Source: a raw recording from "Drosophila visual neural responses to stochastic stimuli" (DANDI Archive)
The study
The authors image neurons of the motion-detection circuit in the optic lobe of living Drosophila by two-photon microscopy during visual stimulation. They alter ion channel expression in single cell types to ask how input timing relates to the speed tuning of the direction-selective T4 (light-edge) and T5 (dark-edge) cells.

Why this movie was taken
It is one of many recordings of the response dynamics of individual cell types. This is a control female (Mi4_GC6f, no manipulation listed); another file in the set has cacophony RNAi in Mi4. Mi4 neurons, inhibitory medulla inputs to T4, express GCaMP6f (brighter when calcium rises; excitation 930 nm). One fluorescence panel, scale not recorded. The clip covers 0 to 59.69 s in 195 frames, each averaging 4 raw frames (about 0.31 s) from raw frames 2493-3272 of 11369, so faster changes are blurred. Times assume 13 Hz; the file also says 3 Hz, taken to be an error. The stimulus and its timing in this clip are not stored. The data appear already motion-corrected (black margins or jumps possible); contrast is fixed, with 1 px smoothing and no bleaching correction. Stripes or uniform flicker are probably stray stimulus light. Orientation may be rotated or mirrored. The clip was not chosen for its content and may be uneventful.

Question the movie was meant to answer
Does calcium signal in control Mi4 neurons change over time during a visual-stimulus session, and if so where, when and how?

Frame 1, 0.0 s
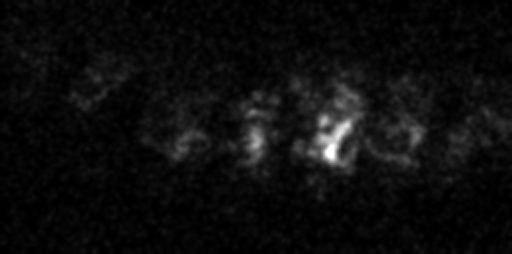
Mi4 neurons are GABAergic cells that repeat column by column through the fly's medulla, so neighbouring cells sample neighbouring points in visual space. From other work, Mi4 is an ON cell: it depolarizes when its point brightens, with a relatively slow, sustained response. In layer M10 it inhibits T4 dendrites on the side that preferred-direction motion reaches last. Its delayed, lasting inhibition therefore helps suppress motion in the opposite direction, and its timing should influence T4's speed tuning. Cacophony, the voltage-gated calcium channel subunit knocked down in a companion file, is a candidate for shaping that timing; this control fly shows Mi4 with its channels intact.

Here the Mi4 arbors form a row of separate patches with dark gaps between them, as expected for columnar processes cut along one medulla layer, probably terminals in M10, though the layer cannot be confirmed. GCaMP6f signal is very uneven: one arbor has a strong, curved process with bouton-like swellings, its neighbour in the row is moderate, and the others are faint, looped outlines. The bright arbor may hold more calcium because its point in space was recently lit, but higher indicator expression or better focus would look the same. Only changes over time can separate these.

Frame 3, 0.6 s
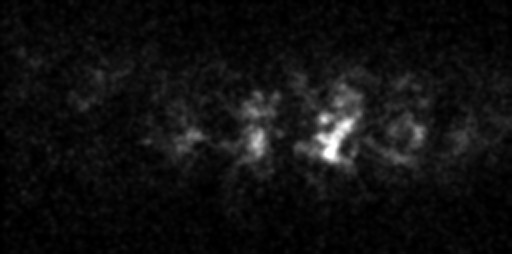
The Mi4 arbors brighten slightly together over the first 0.6 s, so this is not an event in the brightest arbor alone. Its main process gains about 10 to 20%, and the moderate neighbour, the looped arbor and the faint arbors on either side gain about as much. A rise shared along the row is what a light increase over the whole sampled area would produce: each Mi4 would depolarize and calcium would enter through voltage-gated channels, probably with cacophony among them.

The step covers only two or three frames, though, and photon noise in the dim arbors is nearly this large. A small focus shift or a change in excitation could also lift every arbor at once, and the moderate neighbour's fine upper branches differ in each frame, as expected from noise in a dim structure. The rise must hold or build to count as Mi4's sustained ON response, and the uneven baseline between columns remains unexplained.

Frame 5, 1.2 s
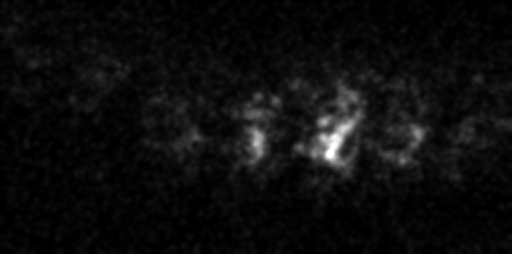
The small shared rise in the Mi4 arbors ends as it began, in all columns at once. The moderate neighbour is brightest at 0.9 s and loses about a fifth of its signal by 1.2 s. The upper half of the brightest arbor's main process falls by a similar fraction while its base stays bright, and the looped and faint arbors also dim. A sustained ON response in Mi4 should have kept building or held, so no lasting response has started here.

A shared fall in calcium as a brightening ended could do this, with pumps and exchangers clearing calcium and GCaMP6f releasing it within a few hundred milliseconds. A slight focal shift is at least as likely, since nearly all of the fall comes in a single 0.3 s step and a thin loop beside the bright process becomes clearer as other branches fade. The ranking of the arbors is unchanged, so their differences so far look like stable baseline calcium, expression or depth.

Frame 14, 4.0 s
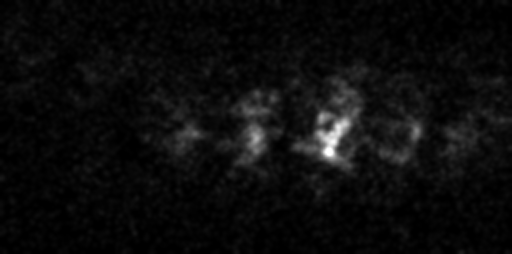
The looped Mi4 arbor and the fine upper branches of the brightest one lose signal slowly through this interval, by about a quarter and a fifth between 1.5 and 4.0 s, while the brightest arbor's base stays within a few percent. The outermost faint arbor beyond the moderate neighbour fades too. A calcium fall after the end of a brightening could look like this, with weakly filled branches showing it better than the intense base. The faint arbors next to the looped one and to the moderate neighbour do not clearly follow, so a small depth change remains possible.

From other work, GCaMP6f signal falls within a few hundred milliseconds once calcium clears, so the bright base, steady for nearly 3 s, is not the tail of a brief response. At 4.0 s the short side branch of the bright arbor is stronger and joins the main process in a small loop, while the moderate neighbour's main process drops by about a fifth. Opposite calcium changes in two columns could do this, but the change is new in this frame and alters shape as well as brightness, so a slight focus shift is more likely.

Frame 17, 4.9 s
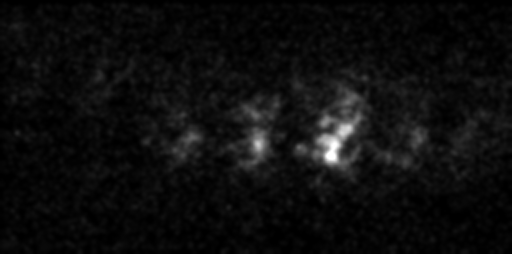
The Mi4 arbors remain at the low level they had reached, with no calcium response that builds or travels from column to column. The small loop in the brightest arbor opens by 4.3 s, leaving its side branch as separate swellings. By 4.9 s the main process also looks beaded, while its base stays intense throughout. Calcium entering on depolarization should brighten connected parts of the arbor together, although local differences between boutons are possible. This reshuffling of detail around a steady base therefore fits a slight focus shift better, and it supports reading the loop at 4.0 s that way.

The moderate neighbour's main process is compact again from 4.3 s, so its dimming at 4.0 s did not last, although it weakens once more at 4.9 s. The looped arbor and the faint one beyond it are both fainter at 4.9 s, after holding until 4.6 s. Calcium may be falling in these two columns, but one frame of dim structures cannot separate this from noise or focus.

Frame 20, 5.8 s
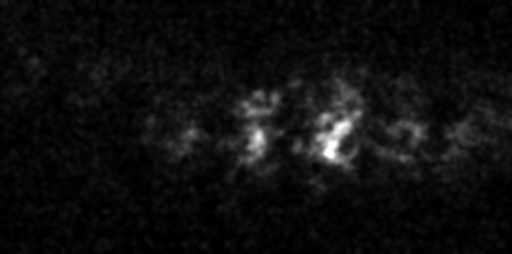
Several Mi4 arbors gain signal together, a likely start of a calcium rise. From 5.2 to 5.8 s the looped arbor beside the brightest one regains its outline, and the faint arbor beyond it becomes clearer at 5.5 s and reaches its highest level so far. The brightest arbor's main process fills in from beads to a continuous strand, and the moderate neighbour's main process gains about a third over 4.9 s, with sharper upper branches by 5.8 s. The faint arbor on the moderate neighbour's far side does not rise.

Brightening over only part of the visual field could depolarize adjacent Mi4 cells this way, and a build-up over about 0.6 s would suit their slow, sustained responses. The brightest and looped arbors have not yet exceeded their level in the first second, however, and a slight focal shift or tilt could sharpen these columns together. A real response should now hold for longer than the shared step at the start did. The looped arbor's fading at 4.9 s reversed by 5.2 s, so it was probably not a lasting calcium fall.

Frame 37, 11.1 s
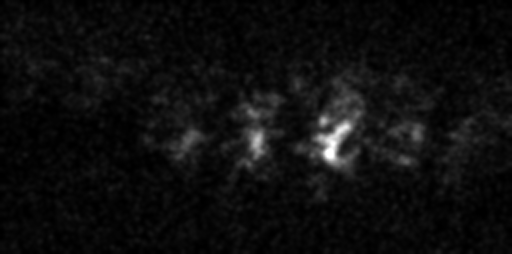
The rise that began near 5.5 s is sustained in most Mi4 arbors for about 4 s, as expected of a slow ON response. The looped arbor continues upward to about 7.7 s and then stands more than a third above its level at 5.8 s, both edges of the loop brightening together. The faint arbor beyond it holds its gain, and the brightest arbor's upper process and fine branches stay high to about 9 s, while its intense base changes by less than a tenth. The faint arbor on the moderate neighbour's far side joins late, from about 7.7 s.

All but that last arbor decline between about 9.5 and 11.1 s, so calcium was probably raised for a few seconds and then cleared. Light reaching these columns for that time would do it, with Mi4 releasing more GABA meanwhile. The arbors keep nearly the same shape as they brighten and dim, which favours calcium over a focus change, although brain movement cannot be ruled out.

The moderate neighbour is the exception: it peaks by 6.5 s, dims by 7.7 s and only fluctuates afterwards, perhaps because its point in space is lit differently.

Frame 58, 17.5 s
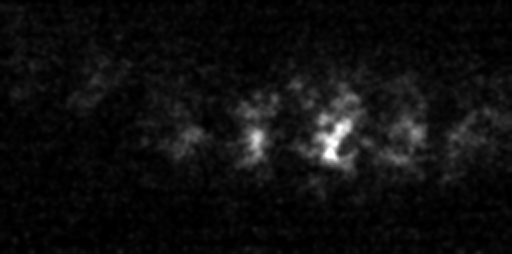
The Mi4 arbors stay low for several seconds and then rise together again, about 10 s after the first rise. From 11.1 to 15.4 s the looped arbor, the faint one beyond it and the upper process of the brightest one are all near their low levels. From about 16 s the looped arbor gains roughly half, and the faint one beyond it and the brightest arbor's upper process each gain about a quarter or more by 17.5 s. This repeats the pattern of the earlier rise in the same three columns, with both edges of the loop brightening together.

A repeated light increase over these points in space would depolarize the cells and admit calcium in this way, over about 1 to 2 s. Movement of the brain locked to the same event could imitate it, but would be expected to change the arbors' shapes, which hardly alter. The moderate neighbour dims at 13.2 s and recovers by 14.2 s, out of step with the others, and is only slightly higher at 17.5 s, so it again follows poorly. The upper branches of the two strongest arbors are visible again at 17.5 s, so their earlier weakening was not mainly bleaching, which would not reverse this way.

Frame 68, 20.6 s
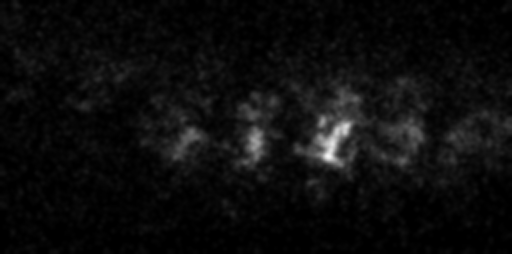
The second calcium rise in the Mi4 arbors holds for about 3 to 4 s and then begins to subside. The looped arbor dips at 18.5 s but is strongest near 19.4 s, the faint one beyond it stays high throughout, and the brightest arbor's upper process and fine branches peak at about 19 to 19.4 s. The faint arbor on the moderate neighbour's far side again joins late, rising from about 18.8 s. A sustained ON response to light at these points in space would hold in this way, keeping Mi4's GABA release raised.

By 20.6 s the brightest arbor's main process, fine branches and curved side branch are all weaker by about a fifth or more, and the looped arbor has also started down. Parts of one arbor dimming together suit a fall in calcium better than refocusing, which should trade one branch for another. The outer faint arbor has not fallen yet, so the columns do not decline in perfect step. The moderate neighbour is weaker than at 17.5 s, mostly from 18.5 s onward, and shows no plateau.

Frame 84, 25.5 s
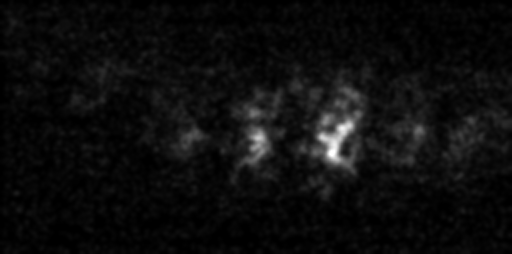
The Mi4 arbors return to low calcium between responses. The looped arbor falls to about its earlier low level by 22.5 s, the faint one beyond it loses about half its signal, and the brightest arbor's upper process is at its weakest between 22.5 and 23.1 s. The faint arbor on the moderate neighbour's far side falls later, mostly from 24 to 25.5 s. Calcium clearing after light left these points in space would produce this fall, lowering Mi4's inhibition of T4 until the next stimulus.

The brightest arbor's base stays intense and dims by only about a tenth, so its resting signal is high whether or not the cell responds. Its main process recovers partly by 24 to 25.5 s, and the faint arbor beyond the looped one is rising again at 25.5 s, while the looped arbor is still at its lowest.

The moderate neighbour dims at 23.1 s and is back by 24.3 s, and by 25.5 s its main process resolves into fine branches. Calcium alone should not reveal finer branching, so a small tilt or depth change probably contributes in that column.

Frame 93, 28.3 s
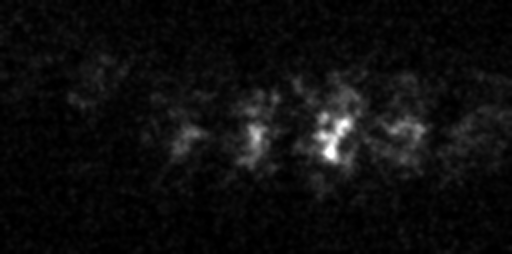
A third calcium rise spreads through the Mi4 arbors, about 10 s after the second. The faint arbor beyond the looped one is high by 26.2 s, and the brightest arbor's upper process and fine branches gain about a tenth to a fifth by 26.8 s. This time the moderate neighbour gains a similar amount for about a second. The looped arbor follows only later, gaining about two thirds over its 25.5 s level by 28.3 s, with its lower edge also stronger.

The interval between rises is close to 10 s each time, which points to a repeating stimulus. Other control flies in the same set also show Mi4 signal cycling at about 10 s, and independent animals would not be expected to share that interval by chance. Each rise builds over 1 to 2 s, in keeping with Mi4's slow ON response. The looped arbor's delay could reflect when its point in space was lit, although the order of the columns differed in the second rise, so no steady direction of travel is shown.

The moderate neighbour loses its fine branching by 25.8 s, so slight changes in depth are superimposed on the rise.

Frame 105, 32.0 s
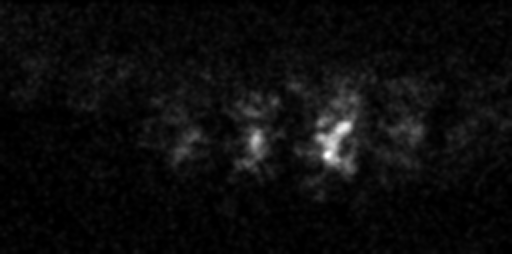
The third calcium rise ends in most Mi4 arbors together. The looped arbor stays high to about 30 s, with brief softening, then loses more than a third of its upper edge by 32.0 s. The faint arbor beyond it falls by about 40% over the same time, and the brightest arbor's upper process and fine branches by about a tenth. The faint arbor on the moderate neighbour's far side, which is strongest near 29.2 s, also declines. This is the same sustained rise and slow fall as in the two earlier cycles, so the looped arbor's gain at 28.3 s was probably part of a real response rather than focus moving through the loop.

Light leaving these points in space would lower calcium in this way, and the decline over about 2 s is slower than GCaMP6f alone would impose. At 32.0 s itself the moderate neighbour and the brightest arbor's base are also weaker, but only for a frame or so, while the curved side branch is spared. That extra dip on top of the slower fall fits noise or a small depth change.

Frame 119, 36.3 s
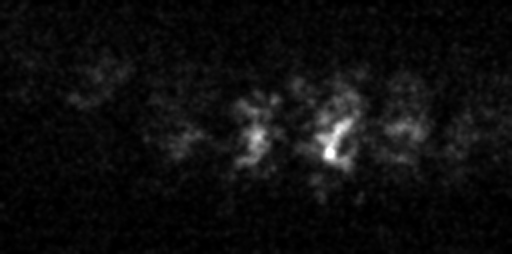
The Mi4 arbors remain at low calcium until about 35 s, and a fourth rise then begins. The looped arbor and the faint one beyond it stay at the level reached at 32.0 s rather than recovering at once, while the brightest arbor's base returns to its usual intensity by the next frames and its upper process is steady. A low state lasting about 3 s suits Mi4 without stimulation, and the high base suggests a resting signal that does not depend on the stimulus.

From about 35.4 s the faint outer arbor gains about half and the looped arbor about a third by 36.3 s, with its lower edge strengthening too. The outermost faint arbor, beyond the moderate neighbour's far side, also becomes clearer from 34.8 s. This onset is again about 10 s after the last, so it fits a repeating light increase. The brightest arbor has hardly joined yet, except in its fine upper branches. The moderate neighbour dips at 35.7 s and recovers, and its slanting lower branch, distinct from 33.5 s, favours a focus change there.

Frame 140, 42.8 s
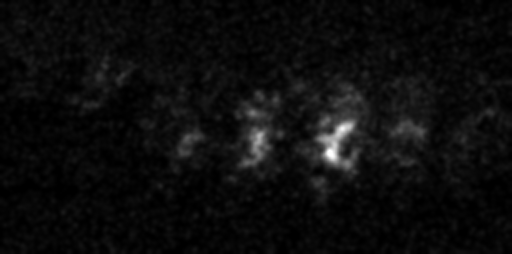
The fourth calcium rise peaks and then falls across most of the sampled Mi4 row. The looped arbor is strongest near 37.8 s, with a clear ring at 38.5 s, and weakens from about 40 s until its upper edge is little more than half its peak and its lower edge half. The edges fade together. Less light at these points in space would lower calcium in this way and reduce GABA release onto T4.

The brightest arbor shares this course. Its upper process and fine branches climb to about 40 s, later than the looped arbor, and by 42.8 s have lost about a fifth and a third, while its base dims less. The faint arbor beyond the looped one falls by about half. The moderate neighbour is also high through 40.3 s and then drops by about a fifth, so this cycle includes it more than the second did. Only the faint arbor on its far side is out of step, rising to about 41.5 s before falling. A decline in several columns, about 10 s after the previous one, fits the end of a stimulus better than bleaching or tilt.

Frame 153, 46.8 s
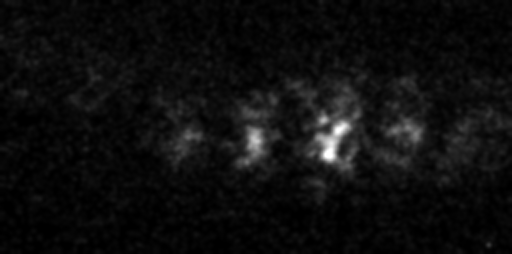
The Mi4 arbors are low until about 45 s, and a fifth calcium rise then begins in the same columns. The looped arbor is weakest near 44.6 s, when the brightest arbor's upper process is also at a minimum. From about 45.5 s the faint arbor beyond the looped one becomes more evident as a diffuse patch. The looped arbor regains nearly half its signal by 46.8 s, both edges returning, and the brightest arbor's base and main process look fuller. The faint arbor on the moderate neighbour's far side recovers as well.

The onset is again about 10 s after the last, so light returning to these points in space is the simplest cause, and the build-up over 1 to 2 s suits a slow, sustained ON response. The moderate neighbour instead dips at 46.2 s and only recovers by 46.8 s, so it takes no part in this rise. A column that responds weakly between columns that respond well could have its point in space outside the changing part of the scene, or could lie partly out of the plane sampled here. The outermost faint arbor only fluctuates.

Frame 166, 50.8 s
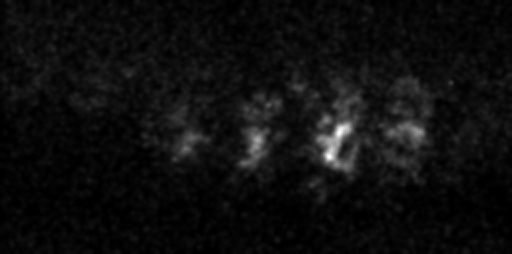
The fifth calcium rise holds in the looped Mi4 arbor for about 4 s but ends sooner in its neighbours. Its upper edge keeps strengthening to about 50 s, and a faint second ring above it becomes clearer from 48.6 s. A sustained ON response to light remaining at that cell's point in space would hold like this, but its peak now exceeds those of earlier cycles and extra structure has appeared, so more of the arbor is probably also coming into focus.

The brightest arbor's upper process stays high to about 48.9 s and has lost about a fifth by 50.8 s, with its base also weaker. The faint arbor beyond the looped one falls to less than half its 46.8 s level and almost disappears. Earlier declines began at about the same point in the 10 s cycle, so falling calcium is expected here, although the outer arbor ends lower than in any earlier low state, which points to slow loss of focus. The curved side branch of the brightest arbor is spared and nearly closes a loop, another sign of a depth change. The moderate neighbour only flickers.

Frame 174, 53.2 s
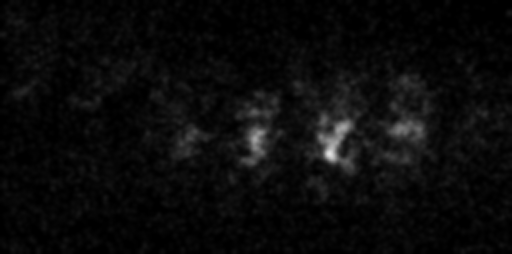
Calcium probably falls across most of the Mi4 row as the fifth response ends. The looped arbor's upper edge drops by about a quarter between 51.4 and 52.3 s and stays there, and its second ring fades with it, so the signal it had kept since 46.8 s is not a permanent change. The brightest arbor's upper process, fine branches and curved side branch all lose a quarter or more by 53.2 s, and even its base dims by about a tenth. The faint arbors beyond the looped one and on the moderate neighbour's far side are weak too.

Parts of one arbor fading together, at the usual point in the 10 s cycle, fit less light at these points in space and lower GABA release. The brightest arbor is now weaker than in any earlier low state, however, while the looped arbor remains stronger than in its own. Bleaching should dim both, so a slow tilt or depth drift is probably added to the cycle. The moderate neighbour fluctuates without a trend, as it does in most cycles.

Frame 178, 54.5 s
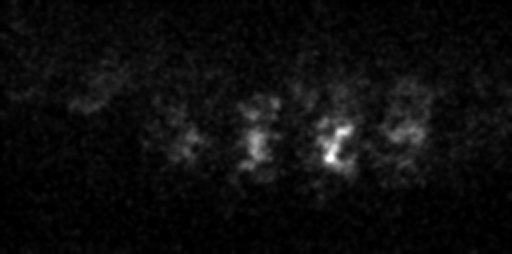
The Mi4 arbors are in the low part of their cycle, and every column lifts briefly at 54.5 s. The brightest arbor's main process gains about a quarter in that single frame, from base to upper tip, and the looped arbor, the moderate neighbour, the faint arbor on its far side and the outermost arbor all brighten with it. Before that frame the brightest and looped arbors had stayed near their 53.2 s level.

A brief light increase over the whole sampled area could depolarize all these cells. A rise within 0.3 s is fast for Mi4, however, and it includes the moderate neighbour, which hardly takes part in the slower responses. The process also sharpens while its curved side branch, clearer at 53.8 s, is softer. A small depth change or a momentary change in excitation is therefore at least as likely as calcium. A sustained ON response should hold in the next frames, and by the timing of the earlier rises one would be expected about a second from now.

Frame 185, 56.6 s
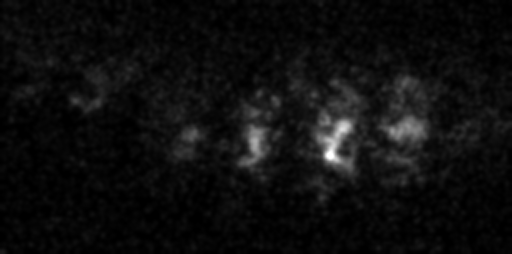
A sixth calcium rise begins in the Mi4 arbors, about 10 s after the fifth, and it is the largest yet in the looped one. The lift at 54.5 s fails its test first: by 54.8 to 55.1 s all the arbors are back at the low level they had before it. From 55.4 s the looped arbor then climbs by about two thirds within 1 s, its upper edge and second ring filling together. The brightest arbor's upper process gains nearly half by 56.3 s and its base about a quarter. The faint arbor beyond the looped one and the outermost arbor also brighten.

Light returning to these points in space would depolarize the cells and open their calcium channels, and a build-up over about 1 s suits Mi4's slow ON response. The moderate neighbour and the faint arbor on its far side partly recover as well. Because the looped arbor reaches a level not seen before while the brightest one stays below its earlier peaks, a slow change of focus probably adds to one column and takes from the other.

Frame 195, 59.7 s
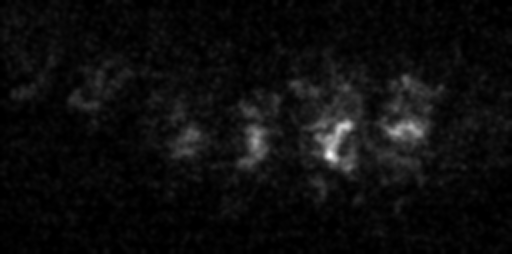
The Mi4 arbors end the clip still in the raised part of their sixth cycle. The looped arbor's upper edge holds near its new high level through 59.7 s, with some softening around 58 s and a clearer upper ring at the end. The brightest arbor's upper process stays well above its level at 55 s, though its base declines again. The faint arbor on the moderate neighbour's far side is fuller from 58.8 s, a late rise like those before, while the moderate neighbour drifts lower. A gain held for about 4 s fits a sustained ON response.

Over the minute, signal rises about every 10 s, from roughly 5.5, 16, 25.5, 35.5, 45.5 and 55.5 s, so a repeating stimulus is the likely cause. A slower change lies beneath it: between the first and last 10 s the brightest arbor loses about a fifth and the arbor beyond the looped one about half, while the looped arbor's upper edge gains half. Opposite trends with altered shapes fit depth drift or tilt better than bleaching. Averaging over repeats aligned to the stimulus would separate the two.

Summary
Mi4 neurons are GABAergic cells repeated in each medulla column. Other work describes them as slow, sustained ON cells: light at a cell's point in space depolarizes it, calcium enters, and it inhibits the base of T4 dendrites (PMC5435463, PMC5582866, PMC8891015). Here GCaMP6f shows a row of unequal Mi4 arbors in which most rise and fall together about every 10 s. Rises start near 5.5, 16, 25.5, 35.5, 45.5 and 55.5 s, build over 1 to 2 s, last about 4 to 5 s and then subside. Averaged over each cycle, the looped arbor's upper edge is 30 to 65% stronger in the high part than in the low part, the faint arbor beyond it 20 to 50%, and the brightest arbor's upper process 7 to 30%. The brightest arbor's intense base changes much less.

A slower change lies beneath the cycle. Between the first and last 10 s the brightest arbor loses about a fifth and the arbor beyond the looped one about half, while the looped arbor's upper edge gains half. The arbors' shapes change with this trend but little within a cycle, which favours slow tilt or depth drift for the trend and calcium for the cycle.

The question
Yes, the signal changes over time, most clearly as a 10 s cycle in the brightest arbor, the looped arbor and the arbor beyond it. It is weaker and about 2 s later in the faint arbor on the moderate neighbour's far side, weak in the outermost arbor, and not detectable as a regular cycle in the moderate neighbour. Dark tissue shows no such cycle. Four other control flies in the set also cycle at about 10 s, so a repeating visual stimulus is the likely cause, with Mi4 calcium following it in a slow, sustained way. The stimulus is not stored, so I cannot say whether the rises mark light, contrast or motion. Brain movement locked to the stimulus is less likely but not excluded. Single-frame steps, as at 54.5 s, remain within noise, focus or excitation changes. The order of the columns varies, so no travelling response is shown, and averaging over 0.31 s hides faster responses.

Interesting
1. Neighbouring Mi4 arbors take part unequally: the moderate neighbour barely follows the cycle although columns on both sides of it do. Its point in space may lie outside the changing part of the scene, or its calcium may respond less. I am fairly confident of the difference but not its cause. Mapping each column with small light spots would decide.

2. In the brightest arbor the fine branches change by 20 to 35% over a cycle, and the base by only 2 to 16%. The base could hold high resting calcium or more indicator, leaving less room for a rise, which would affect tonic GABA release. Its brightest parts also reach the display limit, so confidence is low. A co-expressed red reference protein and unclipped data would test this.

3. Some Mi4 arbors look hollow: the looped arbor, and the side branch of the brightest one. Mi4 processes may wrap around other neurites in the column, placing their synapses at its edge. The shape recurs, at 0.0 and 5.8 s for example, so I am moderately sure of it but unsure of its meaning. Labelling T4 dendrites and Mi4 release sites together, or comparison with electron-microscopy reconstructions, could test it.

